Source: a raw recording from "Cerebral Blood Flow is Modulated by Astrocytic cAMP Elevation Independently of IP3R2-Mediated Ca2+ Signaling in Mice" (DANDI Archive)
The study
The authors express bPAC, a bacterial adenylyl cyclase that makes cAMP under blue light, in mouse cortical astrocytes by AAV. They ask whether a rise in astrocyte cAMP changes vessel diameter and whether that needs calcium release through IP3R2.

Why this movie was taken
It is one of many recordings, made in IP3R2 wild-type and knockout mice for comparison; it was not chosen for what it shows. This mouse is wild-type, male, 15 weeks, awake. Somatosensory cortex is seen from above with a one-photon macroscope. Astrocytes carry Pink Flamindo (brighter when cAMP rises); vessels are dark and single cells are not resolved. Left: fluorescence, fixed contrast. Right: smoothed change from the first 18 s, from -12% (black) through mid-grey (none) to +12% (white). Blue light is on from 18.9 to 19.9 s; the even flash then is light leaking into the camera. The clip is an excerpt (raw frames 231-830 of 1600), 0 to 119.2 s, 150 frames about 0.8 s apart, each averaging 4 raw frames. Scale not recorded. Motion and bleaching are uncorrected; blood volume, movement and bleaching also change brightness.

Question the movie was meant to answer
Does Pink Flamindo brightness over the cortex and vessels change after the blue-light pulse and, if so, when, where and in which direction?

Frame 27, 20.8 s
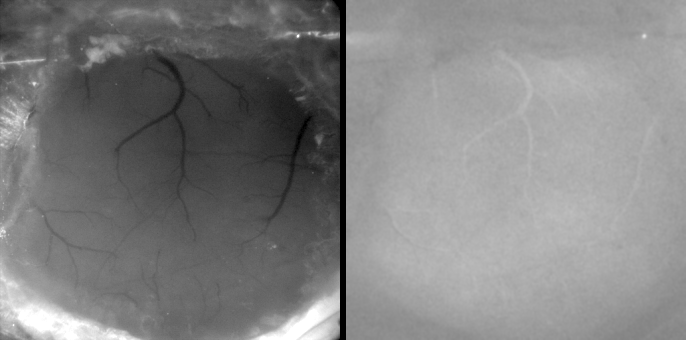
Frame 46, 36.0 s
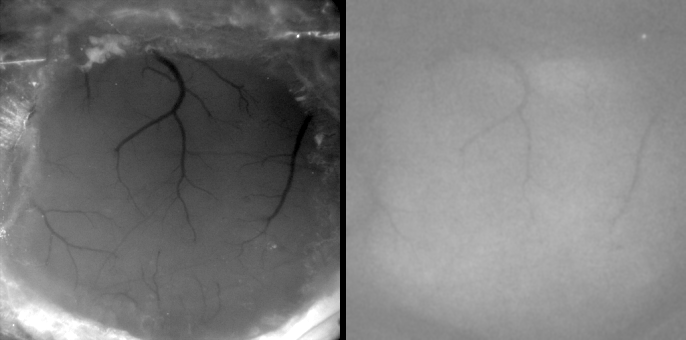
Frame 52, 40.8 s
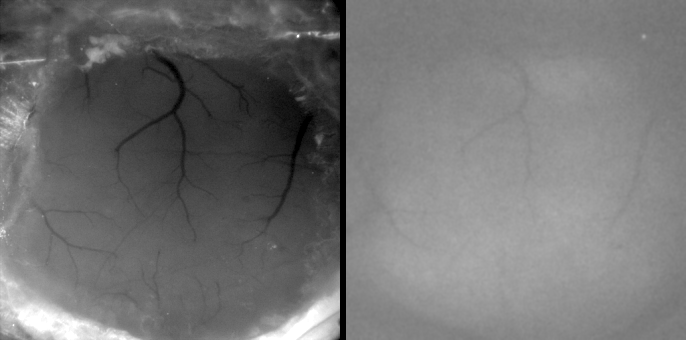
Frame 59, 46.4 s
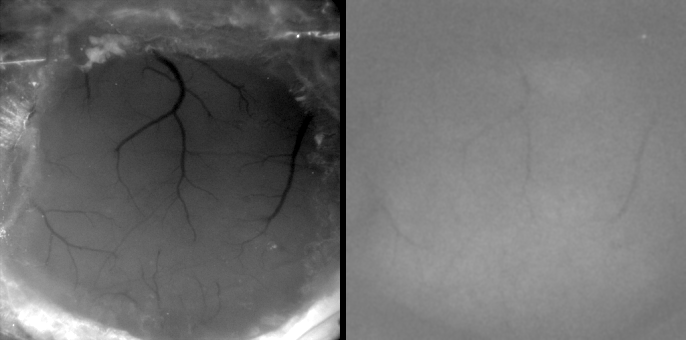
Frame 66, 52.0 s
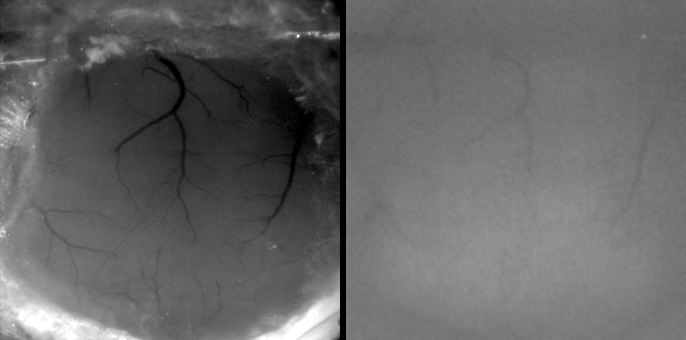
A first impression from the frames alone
Peak size and duration of the Pink Flamindo gain are uncoupled: a patch as bright as the lower cortex loses its gain much sooner. Seen: the patch beside the upper central trunk and the lower cortex both exceed the rest of the upper cortex by about one point on the plateau (27-36 s). The patch has almost gone by 52 s, while the lower cortex keeps about 3% over tissue outside the window and still stands out as a broad band at 57.6-60.8 s. Inference: a single scale factor such as sensor expression cannot give equal peaks with different decays. The lower cortex may receive more effective bPAC drive that saturates the sensor, so the signal stays high while cAMP falls, or its astrocytes may clear cAMP more slowly. The patch may instead be a local light or photoactivation effect that decays on its own time course.

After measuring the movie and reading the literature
Equally bright cAMP regions fade at different speeds
After one blue-light pulse, a patch in the upper cortex brightens nearly as much as the lower cortex but fades about 8 s sooner, because it follows the quicker fading of the whole upper half; why the two halves differ is not known.

The cause of this difference is untested: these movies have one pulse length, no sensor-only control and no map of the blue light. What is seen is solid. The patch beside the upper trunk rises 4.7% and the lower cortex 4.9%, yet at 53-60 s they stand 0.6 and 2.6 points over outside tissue. Half-times after the pulse are 22.7 and 31.0 s. Of lower-half blocks with the patch's peak, 91 of 91 here and 31 of 31 in this mouse's other recording outlast every patch block, whichever baseline, peak window, decay level or panel is used. Blocks share scattered light, so this is one mouse, filmed twice.

Two corrections narrow the claim. Peak and duration are loosely coupled, not uncoupled: they correlate positively in 6 of 6 recordings, rho 0.20-0.64. And the patch has no timing of its own; it fades like the upper cortex around it, so it is a bright spot on a smooth gradient of duration.

Half-times at matched peak spread well beyond pixel noise in 6 of 6 recordings, probably four animals including one IP3R2 knockout, and a single scaled time course fits worse than region-specific ones in all six. Expression scaling alone is therefore disfavoured.

A gradient in effective cAMP drive is my preferred cause, about 40%. Leaked blue light correlates with duration at given peak and baseline in 6 of 6, but a mirrored leak map does nearly as well in several, and allowing for position reduces it to 0.14-0.57. Regional clearance fits as well as drive in 6 of 6. Blood absorption is a real rival here: brightness fluctuations are stronger in upper cortex and track shorter durations in both recordings of this mouse, though not in the others, and correcting for them does not equalise the decays.

Could processing have made it? Four-frame averaging (0.8 s) and smoothing are far finer than an 8 s gap, and the unsmoothed left panel agrees. Bleaching is uncorrected, but the gap holds with and without drift removal. The excerpt ends at 119 s, when both traces have been level since about 88 s. Widefield scatter blurs regions together and may reduce the contrast; optical weighting of depth cannot be excluded.

That stronger bPAC activation gives larger and longer cAMP signals is published for Pink Flamindo in cultured cells and for bPAC in neurons. What remains is a within-window example in astrocytes. The source paper could not be retrieved, only its record.

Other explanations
Regional cAMP clearance: about 20%. FOR: fits as well as drive in 6 of 6 recordings. AGAINST: no independent evidence for it.

Haemodynamic or optical shaping (blood-volume dimming, depth weighting, bone and scatter): about 30%. FOR: spontaneous-fluctuation gain is higher in patch (1.17) than lower (0.86), and gain correlates with half-time at -0.73 and -0.81 in this mouse's two recordings; the upper cortex dips below the late baseline around 58-66 s. AGAINST: gain-weighted removal of the outside trace widens the gap; gain correlates at only -0.24 to +0.25 in the other four recordings. The outside trace also carries scattered signal, so the correction is imperfect and no blood-insensitive channel exists.

Patch as a local light effect with its own decay: under 5%; its timing is that of other upper blocks, and leak there (752) is like upper right (767).

Motion, bleaching, display scaling: under 3%.

Expression scaling alone: disfavoured in 6 of 6 recordings, unless blood or optics distort the shape.

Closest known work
Nearest: PMC5544736 (opened, passages), Harada 2017, Pink Flamindo. Same: with bPAC, peak amplitude and duration both depend on blue-light duration; cAMP dissociation constant 7.2 uM. Differs: HeLa cells, whole-cell time courses. Left as new: only that, within one cortical window, regions of similar peak differ in duration.
PMC8522238 (opened, passages): in neurons, longer light gave larger and longer cAMP currents, amplitude saturates, half-decay about 10 s for bPAC. Differs: single neurons, channel readout.
PMC6981284 (opened, passages): Pink Flamindo in cortical astrocytes in vivo; amplitude heterogeneity after noradrenaline release, not explained by probe expression. Differs: no bPAC, no decay map.
PMC12554215 (opened, passages): DdPAC in cortical astrocytes; the word search found no Pink Flamindo or decay passage.
PMC3169605 (abstract only): phosphodiesterase KM shapes cAMP control; bears only on the clearance rival.

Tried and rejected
Patch with its own time course: rejected. Motion: rejected. Baseline, peak-window and threshold choice: gap survives all variants in both recordings. Outside subtraction as equaliser: keeps or widens the gap. Sensor rise inside the leak image: correlation survives, 0.52-0.91. Leak as strong evidence: downgraded, flipped maps correlate nearly as well. Blood-volume gain as a general cause: inconsistent across mice, but not excluded in this mouse. Separating drive from clearance: failed in 6 of 6. A check crashed on syntax and was rerun as a check.

